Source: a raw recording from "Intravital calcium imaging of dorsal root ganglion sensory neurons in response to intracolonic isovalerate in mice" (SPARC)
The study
The authors image the exposed L6 dorsal root ganglion of live, isoflurane-anaesthetised NaV1.8-GCaMP6s mice by confocal microscopy. Isovalerate (200 µM) is delivered through a rectal catheter, with or without alosetron, a 5-HT3 receptor antagonist, given 10 minutes earlier, to test whether serotonergic signalling is involved.

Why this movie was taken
It is one of many recordings from females and males, made to compare activity at baseline and after the enema. This animal is in the alosetron plus isovalerate group. Single panel; grey is GCaMP6s in NaV1.8 neurons, brighter when calcium rises. There are 495 frames from 0 to about 1003 s, about 2 s apart (the dataset notes say 1 frame per second). Scale 1.66 µm per pixel, field about 850 µm wide. The enema time and the protocol step covered are not recorded, so baseline and treatment cannot be separated from the record. Frames are lightly smoothed, gamma 0.7, with one contrast for the whole movie. Movement is not corrected, so shifts or focus changes can mimic brightness changes. It was not chosen for what it shows and may be uneventful.

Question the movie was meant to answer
Does calcium in L6 sensory neurons change during the recording, in which cells and when, in a mouse assigned to alosetron plus isovalerate?

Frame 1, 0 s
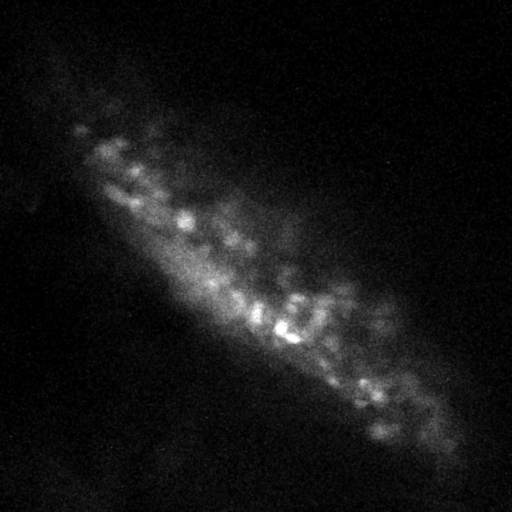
The L6 dorsal root ganglion holds the cell bodies of sensory neurons, each with one axon branch to the periphery and another to the spinal cord. NaV1.8 marks mostly nociceptors, and only a minority of L6 neurons would be expected to innervate the colon. When spikes invade a soma, voltage-gated channels admit calcium and GCaMP6s brightens, then fades over seconds, so frames 2 s apart should catch bursts but may miss brief, weak firing. From other work, isovalerate stimulates enterochromaffin cells in the gut lining, and the serotonin they release excites afferent endings through 5-HT3 receptors. Alosetron should block that step, leaving any serotonin-independent drive.

Here, labelled somata roughly 20–30 µm across, a size typical of small to medium neurons, crowd along one side of the ganglion, among diffuse signal that is probably out-of-focus cells and axons. Dark spaces between them may hold NaV1.8-negative neurons, glia or vessels. Two touching profiles in the middle of the ganglion are brightest, and many neighbours are dim. A single frame cannot say whether the bright cells are firing, or simply express more sensor, have higher resting calcium or lie closer to focus. The resting or active state of each neuron therefore remains open.

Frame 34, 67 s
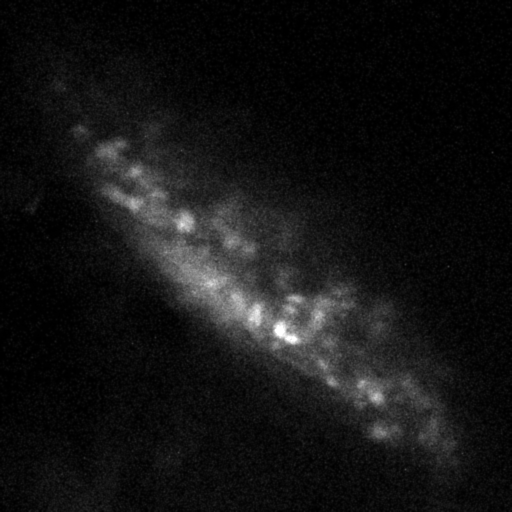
Several neurons raise their calcium in this first minute, each at its own time. The flattened neuron in the group toward the far end, past the bright pair, is nearly dark at 12 s, rises within about 4 s to high signal at 22 s, holds it with dips until about 60 s and is almost dark again at 67 s. The soma touching it stays level throughout, so calcium explains this better than movement. Because GCaMP6s fades within seconds of a burst, about 40 s of signal needs repeated firing.

Shorter rises occur elsewhere: two small neurons toward the tip at about 24–26 s, a dim neuron wedged between the bright pair and the elongated soma beside it at 30–44 s, a broad, blurred one beside the middle cluster at about 40 s, and a small one beside the outermost cluster at the opposite end at about 52 s. Most other somata show no such transient, so activity is sparse but spread along the ganglion. Spontaneous discharge and peripheral input are both possible, and fewer than 10% of L6 neurons serve the colorectum (PMC6513768).

The brightest member of the pair is at the display ceiling, so its apparent steadiness cannot be read as constant calcium.

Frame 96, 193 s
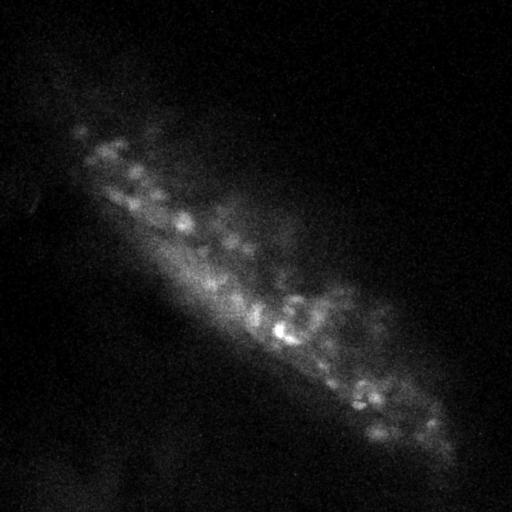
Three small neurons toward the tip discharge together. Two rise at about 75 s and again at 83–91 s, when the third flickers; then all three peak at 160–164, 174–178 and 188–192 s. Each burst lasts about 4–10 s and fades most of the way before the next, as expected if spikes load the soma with calcium and pumps clear it between volleys. A small cell pressed against the flattened neuron also rises at 176 and 190 s. The soma touching the flattened neuron stays level and the tissue scarcely moves during these bursts, so focus is a poor explanation. Agreement to within a frame or two suggests a shared input, perhaps from one patch of periphery, though local coupling within the ganglion is possible.

The flattened neuron follows its own course, high at 77–119, briefly near 130, and again at 140–172 and from 182 s. Beside the bright pair, the wedged neuron rises at 85, 127 and 168 s, roughly every 42 s, and the small one at the opposite end at 83, 119 and 193 s. A small neuron next to the brightest soma of the opposite end swells slowly, peaking near 89 and 176 s.

Several independent patterns therefore run side by side, while most somata show no transients. This neither shows nor excludes a 5-HT3 block, because the enema time is unknown.

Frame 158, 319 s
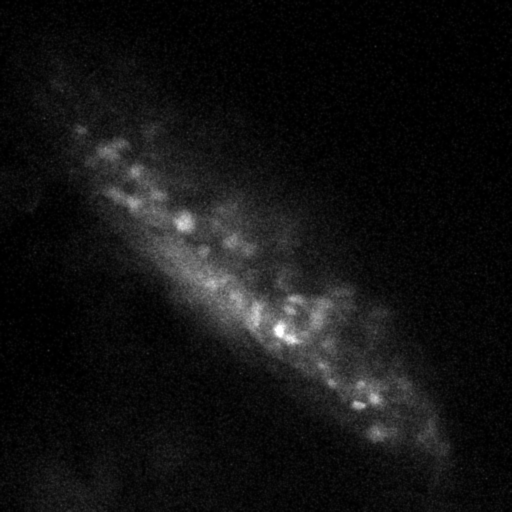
The group of small tip neurons falls largely quiet. After the volley at 188–192 s their signal returns to baseline by about 200 s, in line with calcium being pumped out once spikes stop, and only a weak joint rise follows at 292 s, in two of them and in the small cell pressed against the flattened neuron. Their shared input has probably weakened rather than vanished.

The flattened neuron keeps firing in separate bouts. It is high until 213 s, dark from about 217 to 243 s, high at 245–300 s with a short dip near 273 s, dark again at about 302–314 s, and high from 316 s. The soma touching it does not share these changes, which favours intermittent discharge over a tilt or depth shift.

The rhythmic neurons continue. The wedged cell beside the bright pair rises at 225, 261 and 304 s, the small one at the opposite end at 193, 231, 265 and 316 s, and the slow one next to that end's brightest soma near 251 and again by 319 s. The broad, blurred neuron beside the middle cluster rises at 227, 270 and 304 s, within about 10 s of the wedged cell each time; a shared drive or two similar rhythms could explain that. Nothing ties any of these cells to the colon or to alosetron.

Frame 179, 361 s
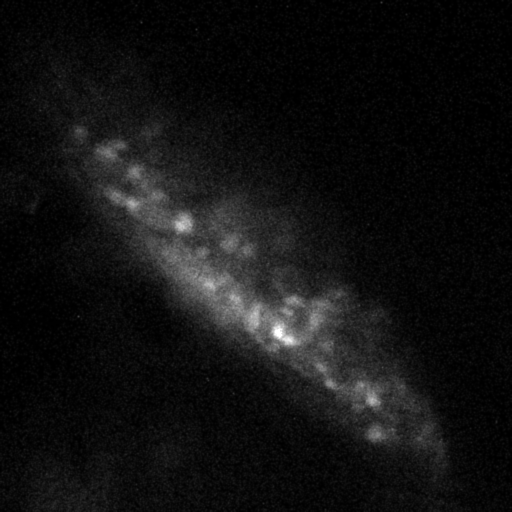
The flattened neuron ends another bout, probably because its firing stopped. It is high at 319 s, dips briefly at about 338 s, is fully back at 342–348 s, then declines over about 14 s to near darkness at 361 s. The dip and recovery fit a short pause between bursts, and the final fall fits calcium being cleared as discharge runs down. The soma touching it dims only slightly over the same period.

Other neurons are active in this interval. The small neuron at the opposite end rises at about 352 s and the wedged cell beside the bright pair at about 357 s, just as the flattened neuron goes dark, while the broad cell beside the middle cluster rises earlier, at about 343 s. The slow neuron next to the opposite end's brightest soma passes a peak near 324 s and declines. Cells rising while another falls argue against a shared focus change and against one input driving them all.

The tip dims gradually, probably as it leaves focus, so the silence of its small neurons is becoming hard to interpret. Activity remains sparse and says nothing specific about 5-HT3 block.

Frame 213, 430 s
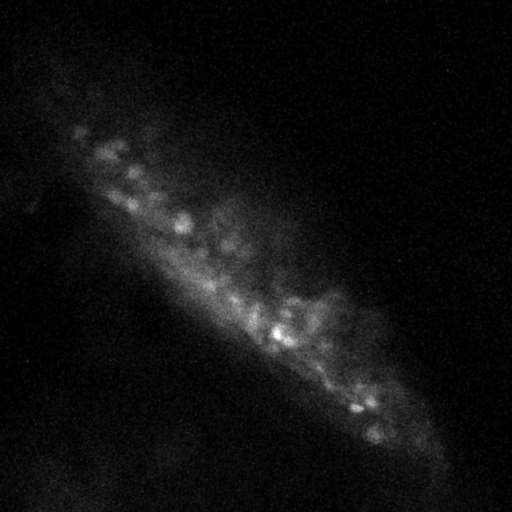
The flattened neuron resumes firing after a mostly silent period of about 45 s, broken by a brief flash at 385–388 s. It is clearly bright at 408 s, weak at about 420 s and brightest near 430 s. Two peaks with a partial dip between them fit separate bursts, each admitting calcium through voltage-gated channels before the previous load is fully cleared. The touching soma meanwhile loses about a third of its starting signal in a slow, smooth fade, probably as this part of the ganglion drifts from focus; the flattened neuron brightens against that trend, which makes activity the better explanation.

The rhythmic cells carry on at their own intervals. The wedged neuron beside the bright pair rises at about 397 s, the small neuron at the opposite end at 381 and 422 s, and the slow one next to that end's brightest soma near 387 s. Their times do not line up with the flattened neuron's bouts, so several generators or inputs are probably acting independently.

The tip is now so dim that silence in its small neurons cannot be read. Spontaneous activity, perhaps promoted by surgical exposure, and peripheral input both remain possible; neither a colonic origin nor an enema response is shown.

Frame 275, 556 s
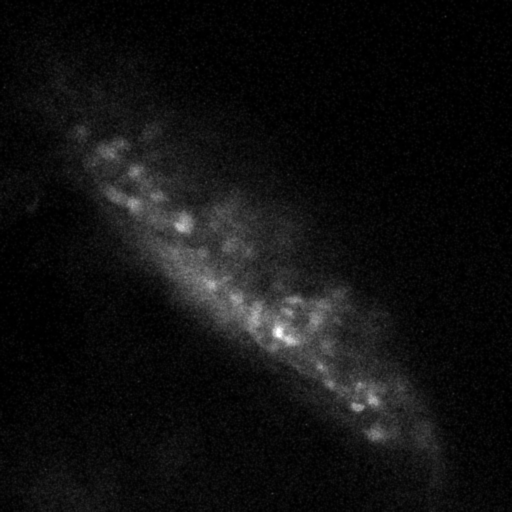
The flattened neuron keeps discharging in separate bouts, with calcium cleared between them. It fades after 442 s, is nearly dark by 446–456 s, bright at 460–479 s, dark again at about 482–508 s, bright from 511 s with a dip near 535 s, and bright at 556 s after another short dip at 552 s. Each rise or fall takes a few seconds to about 20 s, time enough for a burst to load the soma and for pumps and GCaMP6s unbinding to remove the signal. The touching soma slowly dims to about 60% of its starting level near 480 s and then recovers, a smooth course unlike these bouts, so focus drift is present but does not produce them.

The wedged neuron beside the bright pair shows a longer, double-peaked rise at 436–458 s and single ones at 505 and 552 s. The small neuron at the opposite end rises at 464 and 518 s, and the slow one next to that end's brightest soma near 466 and 533 s.

The tip is almost black here, and the broad cell beside the middle cluster is also very faint. Their lack of transients is therefore uninformative. A colonic or 5-HT3-dependent drive remains unproven.

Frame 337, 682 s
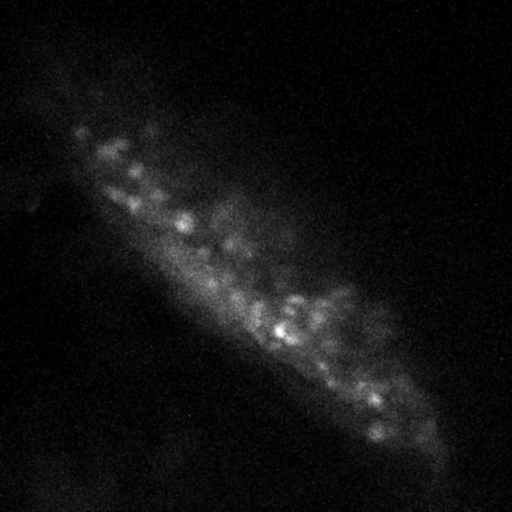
The flattened neuron fires in further bouts and then falls quiet. It is dark briefly near 566–570 s, high at 574–619 s with peaks near 588 and 604 s, dark for a few seconds, high again at 625–659 s, and lost by about 662 s, remaining dark at 682 s. Peaks separated by partial dips suggest bursts that follow faster than calcium can be fully cleared, and the final loss fits clearance after spikes stop. The touching soma stays bright, so local movement is unlikely to explain this silence.

The broad, blurred neuron beside the middle cluster becomes visible again as that part of the ganglion brightens, and it then shows rises of about 8 s at 570, 625 and 678 s. Such brief, repeated rises fit calcium transients in a deeper neuron; slow refocusing restores its visibility but cannot make it flash.

The wedged neuron beside the bright pair rises at about 594 and 641–661 s, the small one at the opposite end at 592, 635 and 663 s, and the slow one next to that end's brightest soma near 600 and 676 s. Each keeps roughly its earlier interval, so nothing in this stretch looks like a new stimulus reaching the ganglion.

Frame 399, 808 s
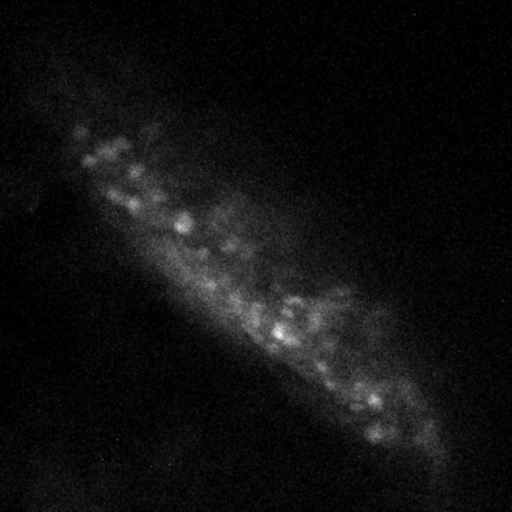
The small neuron at the opposite end, beside the outermost cluster, has its largest calcium rise so far. It gives ordinary brief pulses at 712 and 766 s, then climbs from 795 s to a peak near 804 s, more than twice the usual height, and is still high at 808 s. Its neighbours do not change with it, so a prolonged or faster run of spikes is more likely than drift.

The flattened neuron fires again, so the quiet at 682 s was only a pause. It is high at 694–751 s with a dip near 738 s, dark at about 754–758 s, high at 760–775 s, dark, briefly bright at 789–795 s, and dark again before a faint return at 808 s. The touching soma persists throughout.

The wedged neuron beside the bright pair rises at 702, 745 and 793 s, the slow one next to the opposite end's brightest soma near 749 s, and the broad one beside the middle cluster at about 779 s. A small neuron near the flattened cell's group flashes for only a few seconds at 755 and 800 s.

One cell's stronger burst, with the other rhythms unchanged, is not broad recruitment, and it cannot be tied to the colon or to 5-HT3 block.

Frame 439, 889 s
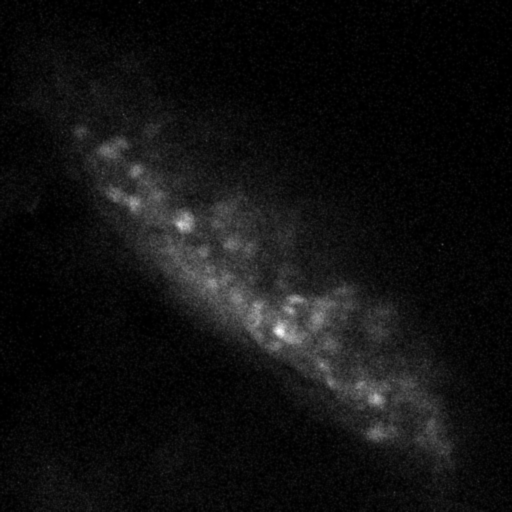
The small neuron at the opposite end finishes its large calcium rise and returns to brief pulses. Its signal falls back by about 825 s, some 30 s after the rise began, then shows ordinary pulses at about 860 and 868 s and is low at 889 s. Such a slow return fits a long run of spikes that loaded the soma heavily, followed by clearance; its steady neighbours do not suggest movement through focus.

The flattened neuron gives a weak flash at 828–830 s, rises again from 838 s, dips near 848 s, is highest at about 852–866 s and is dark by 884 s. Bursts in quick succession, then silence, would give this shape, and the touching soma stays bright throughout. The two cells are sometimes dark together, but across the recording so far their signals do not follow each other, so no common cause is needed.

The wedged neuron beside the bright pair rises at 842 and 881 s, the broad one beside the middle cluster at 820 and 862 s, and the slow one next to the opposite end's brightest soma near 826 and 885 s. Each continues at about its own earlier pace. No wider recruitment is visible, and no colonic or 5-HT3 effect can be inferred.

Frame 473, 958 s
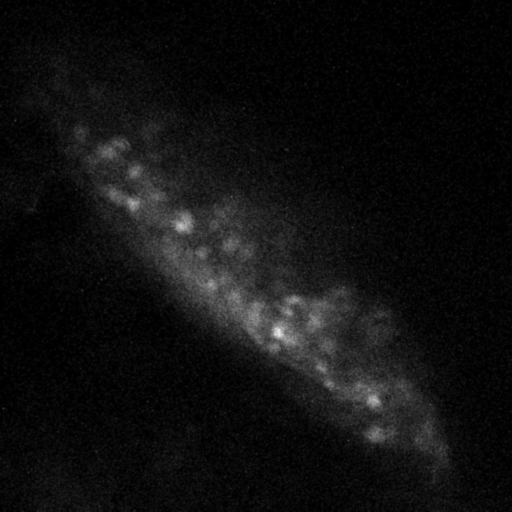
Several neurons toward the tip fire at once at about 899 s. The small tip neuron active at 160–192 s more than doubles its signal within one frame and fades over about 10 s. The small cell pressed against the flattened neuron, another small one nearby and the broad cell beside the middle cluster rise at the same moment, one of the tip neuron's earlier partners rises weakly, and the flattened neuron starts a bout. The soma touching the flattened cell stays level and the tissue does not jump, so a shared volley of input is more likely than a focus shift. This recalls the joint bursts at 160–192 s, though with a different mix of cells.

The flattened neuron outlasts the others. It stays high to about 930 s, nearly disappears, returns weakly at 942–948 s and is dark by 958 s, as sustained and then dwindling spiking would produce.

The wedged neuron beside the bright pair rises at 925 s, the small one at the opposite end at 919 s, and the slow one next to that end's brightest soma near 952 s, so the rhythmic cells keep their own timing. Activity remains sparse, with no demonstrated colonic or 5-HT3 link.

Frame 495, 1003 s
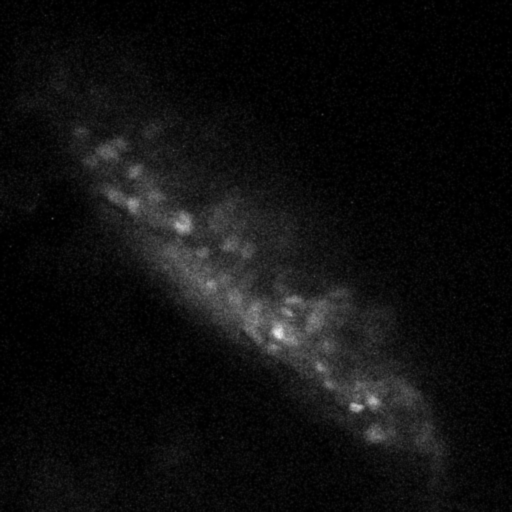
The flattened neuron enters another bout of firing and is still active when the recording ends. Its calcium signal is low at 958 s, flickers weakly at about 964–968 s, is dark at 972 s, then climbs from about 978 s to full brightness by 982 s and stays high through 1003 s with a dip near 992 s. A rise within a few seconds fits a run of spikes opening voltage-gated calcium channels, and more than 20 s of high signal suggests that firing continues. The touching soma persists throughout.

Other neurons are active too. The wedged cell beside the bright pair rises at 970 s, the small one at the opposite end at 960 s and again as the movie stops, and the broad one beside the middle cluster at about 988 s. A tip neuron flickers weakly near 992 s.

Over the whole recording about a dozen neurons show separate calcium transients, several of them at regular intervals, while most labelled somata show none. The bright pair does not hold steady: one member has faded to about 40% of its starting signal, but a nearby elongated soma has faded as much and most labelled cells have dimmed, so bleaching or drift may be enough. Without the enema time or a comparison, this sparse activity cannot demonstrate 5-HT3 block.

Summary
NaV1.8 neurons in the L6 ganglion carry signals from peripheral endings to the spinal cord. When spikes invade a soma, calcium enters through voltage-gated channels and GCaMP6s brightens; once firing stops, pumps clear the calcium. Here about a dozen neurons, scattered along the ganglion, show distinct calcium transients against a majority with none.

Three patterns stand out. The flattened neuron fires in irregular bouts, high for about two thirds of the recording. Several others are rhythmic: a cell wedged beside the bright pair rises about every 47 s, a slow one near the opposite end about every 72 s, and a small one beside the outermost cluster roughly every 41 s, with one much larger rise at 795–822 s. Small tip neurons burst together, mainly at 160–192 s, and one of them joins other cells in a joint event at 899 s. Neighbouring somata lack these transients and the periods differ between cells, so shared movement does not explain them. These times follow the 2 s frame spacing and would halve at the 1 s in the dataset notes.

One member of the bright pair falls to about 40% of its starting signal. A nearby elongated soma fades as much, so bleaching or drift may be enough.

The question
Yes: calcium changes repeatedly in a minority of neurons, from the first minute to the last. The rhythmic cells keep much the same pace throughout, with no step that would mark a response. The clearest change over time is the tip group's cluster of bursts at 75–192 s; its later silence is partly unreadable, because the tip is dim from about 360 to 600 s. No population response is visible.

The movie does not show whether isovalerate or alosetron caused any of this. The enema time is unknown and no cell is identified as colonic. Repeatedly firing neurons also appear in other animals of the study, with and without alosetron. In related published work, basal ganglion activity was higher in females, and alosetron reduced the isovalerate response in males (reviewed in PMC13257258), so ongoing activity in a female is compatible with baseline.

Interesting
1. Rhythmic neurons keep different periods side by side, as separate pacemakers in injured or exposed neurons would, or inputs from several organs or patches of gut wall. The wedged and broad cells rose nearly together until about 304 s and then drifted apart, which suggests similar rhythms rather than one drive. I am confident of the calcium rhythm and not of its source. Nerve block with lidocaine, with colonic and bladder pressure recording, would separate these.

2. The tip neurons' joint bursts, agreeing within a frame or two, suggest shared peripheral input or coupling within the ganglion. I am fairly confident of the synchrony. Blocking the nerve, then gap junctions, would test the two; retrograde tracing would show whether they share a target.

3. Labelled profiles in the middle cluster surround a persistent dark space. It could be a large NaV1.8-negative neuron or a vessel; I have low confidence in either. Dextran perfusion and later NF200 staining would distinguish them.

